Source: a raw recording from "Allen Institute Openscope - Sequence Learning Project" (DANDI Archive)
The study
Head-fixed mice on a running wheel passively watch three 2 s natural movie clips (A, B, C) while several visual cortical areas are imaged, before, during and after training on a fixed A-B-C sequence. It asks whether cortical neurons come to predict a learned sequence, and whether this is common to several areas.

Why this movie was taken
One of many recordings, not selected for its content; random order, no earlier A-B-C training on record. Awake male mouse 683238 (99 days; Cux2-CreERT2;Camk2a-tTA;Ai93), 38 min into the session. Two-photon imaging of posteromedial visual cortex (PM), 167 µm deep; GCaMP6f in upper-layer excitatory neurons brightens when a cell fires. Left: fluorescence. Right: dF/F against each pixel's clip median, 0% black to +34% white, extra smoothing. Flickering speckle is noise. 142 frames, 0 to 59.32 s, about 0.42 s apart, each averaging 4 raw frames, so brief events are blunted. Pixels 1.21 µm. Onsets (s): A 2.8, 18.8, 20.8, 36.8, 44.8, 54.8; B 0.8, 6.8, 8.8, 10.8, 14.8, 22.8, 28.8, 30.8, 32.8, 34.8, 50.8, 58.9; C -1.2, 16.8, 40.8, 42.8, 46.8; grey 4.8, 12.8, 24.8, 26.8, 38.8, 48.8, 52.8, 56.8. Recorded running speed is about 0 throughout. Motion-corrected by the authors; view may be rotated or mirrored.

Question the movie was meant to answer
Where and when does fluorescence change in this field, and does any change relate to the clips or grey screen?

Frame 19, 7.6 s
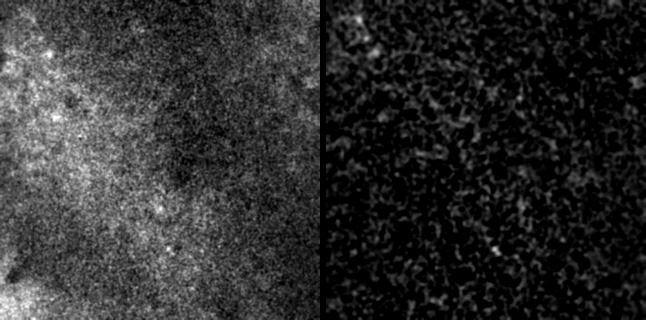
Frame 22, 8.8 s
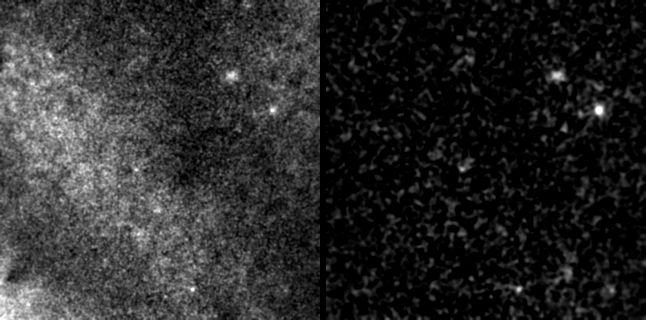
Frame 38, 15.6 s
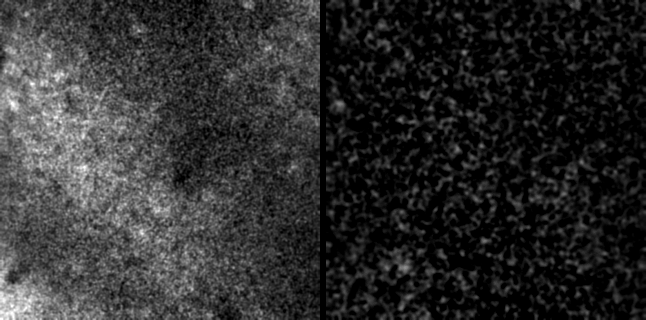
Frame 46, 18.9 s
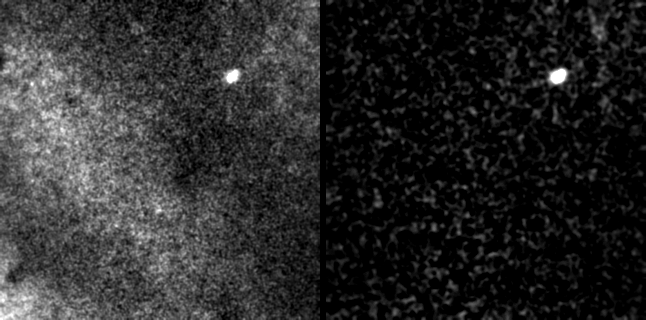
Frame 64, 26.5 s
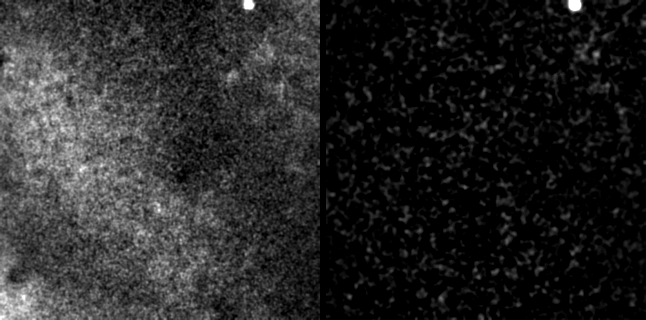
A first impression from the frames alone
The grey neuron's silencing is better locked to clip onset than its firing is to grey onset. Seen in frames and notes: onset in grey varies from about the switch to 1.9 s later. The cell is nevertheless active at or just before the end of every continuous grey stretch (6.7, 14.7-15.1, 28.6, 40.8, 50.5, 54.7 and 58.9 s). It is lost or much reduced within about 1.2 s of each following clip, whether A, B or C. The fall from 15.1 to 15.6 s takes one frame interval. The notes judged each burst to have ended on its own, but seven coincidences make that less likely. Inference: clips may actively suppress this cell through surround or feedforward inhibition, so that grey permits firing and any clip stops it. A cell that builds toward the next clip would look similar. The drop at 29.0 s, about 0.2 s into B, is fast for visual delay plus GCaMP6f decay, so some bursts may end by chance.

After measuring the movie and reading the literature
Any film clip quiets a grey-screen neuron
One nerve cell in a mouse's visual cortex was active mainly while the screen was blank grey and was quiet again within about a second of the next film clip in all seven cases, but it also dimmed during grey several times, so one minute of film cannot show that its stopping is better timed than its starting, or that clips inhibit it.

The tests that this claim needs most could not be run: the full-session unaveraged trace, pupil and eye data, clip contrast over time, and any measure of inhibition. One test that could be run came out against it. The statement that silencing is better locked than firing holds only when the last fall in each grey stretch is measured (SD 0.25 s, against 0.69 s for the rise). With the first fall after each rise the spread is 0.77 s and nothing remains (shuffle p = 0.11).

What stands is simpler. One neuron of 40 sites, at the top edge of this PM field, is active mainly in grey; the true alignment is the best of 142 circular shifts. Its fluorescence falls within 1 s of the clip in 7 of 7 grey-to-clip transitions (thresholds 0.2-0.3), one of them cut by the end of the movie. Across the minute, 2-3 of 9-10 falls occur inside grey without any clip, and the burst before the 6.8 s clip probably ended at or before it. So clips are not needed for a pause, although activity did not outlast a clip's first second.

For a real asymmetry: shuffled durations seldom match the last falls (p 0.003-0.007; 0.017-0.042 without the 4 s stretch), no single transition carries it, and constant random firing in grey reaches the ratio in 5-8% of simulations. Against it, besides the first-fall result: start latency lengthens through the minute, and removing that trend leaves 0.32 against 0.17 s; a ramping rate reaches the ratio in 13-29% of simulations; a second grey-leaning site and an LM cell in another mouse show the reverse. The cell also brightens late in some A clips and slightly after B onset.

Could processing have made it? Motion, edge cropping and screen light are excluded as causes. Averaging four frames blurs times by up to 0.42 s, comparable with the fall spread; calcium decay delays all falls; display clipping lifts the asymmetry (unsaturated rim: 0.64 against 0.35 s). The 59 s excerpt gives only six complete stretches and cannot separate drift from variability.

Mechanism is untested. Inhibition by the clip, loss of a grey-specific drive and a state change at clip onset look the same in a cell with near-zero baseline.

The cell type is known. PMC12094227 describes visual-cortex cells that climb between images, peak at the next onset and rapidly inactivate; PMC10849505 grey-period ramping in V1; PMC7591255 low-contrast-preferring Cux2 cells. Only the single-trial timing asymmetry in PM would be new, and this movie does not establish it.

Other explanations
1. Asymmetry from choosing the last fall, plus drift of the start latency: firing in grey only, several bursts, no special locking. About 50% for the timing asymmetry alone; first-fall analysis removes it, and the constant-rate model reaches the ratio in 5-8% of runs, which counts against chance alone but ignores drift. This rival agrees with the main account of the cell type.
2. Positive response to low-contrast or dark content, including the end of clip A: about 15%. For: late-A values 0.26, 0.16, 0.10, 0.08 in four of six A clips. Against: two A clips near zero. Clip pixels are not available.
3. Anticipation of the next clip: about 5%. Against: random order, 2 or 4 s grey, bursts starting at grey onset, peak at 26.5 s in the 4 s stretch.
4. Self-ending bursts alone: about 5%. Against: 7 of 7 transitions; shuffle p 0.003-0.042 for last falls. For: shuffle p 0.11-0.27 for first falls; dips in grey.
5. State change (pupil, eyes, arousal) locked to clip onset: about 9%; not recorded here, running about zero.
6. Motion, edge cropping or screen light: under 1%.

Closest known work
Nearest: PMC12094227 (opened). Neuropixels during image change detection: visual-cortex clusters 4 and 5 are suppressed during images and raised between them; cluster 5 climbs through the interval, peaks at the next stimulus onset, then rapidly inactivates. Same: quiet with stimulus, active in blank, rapid stop. Differs: trained task, 250 ms images, regular timing, cluster averages. Left as new: only a single-trial timing asymmetry in a PM cell with random 2 s clips, which is not established here.
PMC10849505 (opened): V1 L2/3 imaging; grey-responsive cells, one group about 300 ms after grey onset and another ramping to the end of the 800 ms grey, before training. Differs: V1, gratings, fixed grey.
PMC7591255 (opened): V1 Cux2 L2/3 cells are a mixture of low- and high-contrast-preferring; suppressed-by-contrast neurons 1-5% in older work and largely VIP. Differs: V1, gratings.
PMC13585280 (opened): PM responses to natural scenes; nothing matching in passages read.

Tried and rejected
Better-locked silencing as a general rule: fails with first falls and is reversed in the LM cell and in a second site of the same field. Drift, edge cropping, global brightness, duplicated frames: rejected as causes. Display clipping: asymmetry survives on unsaturated pixels but is weaker. Decay fits for exact end times: move by tenths of a second with the assumed decay. Tests needed but not possible here: full-session unaveraged trace, blanks of unpredictable length, pupil and eye data, clip contrast over time, measurement of inhibition.

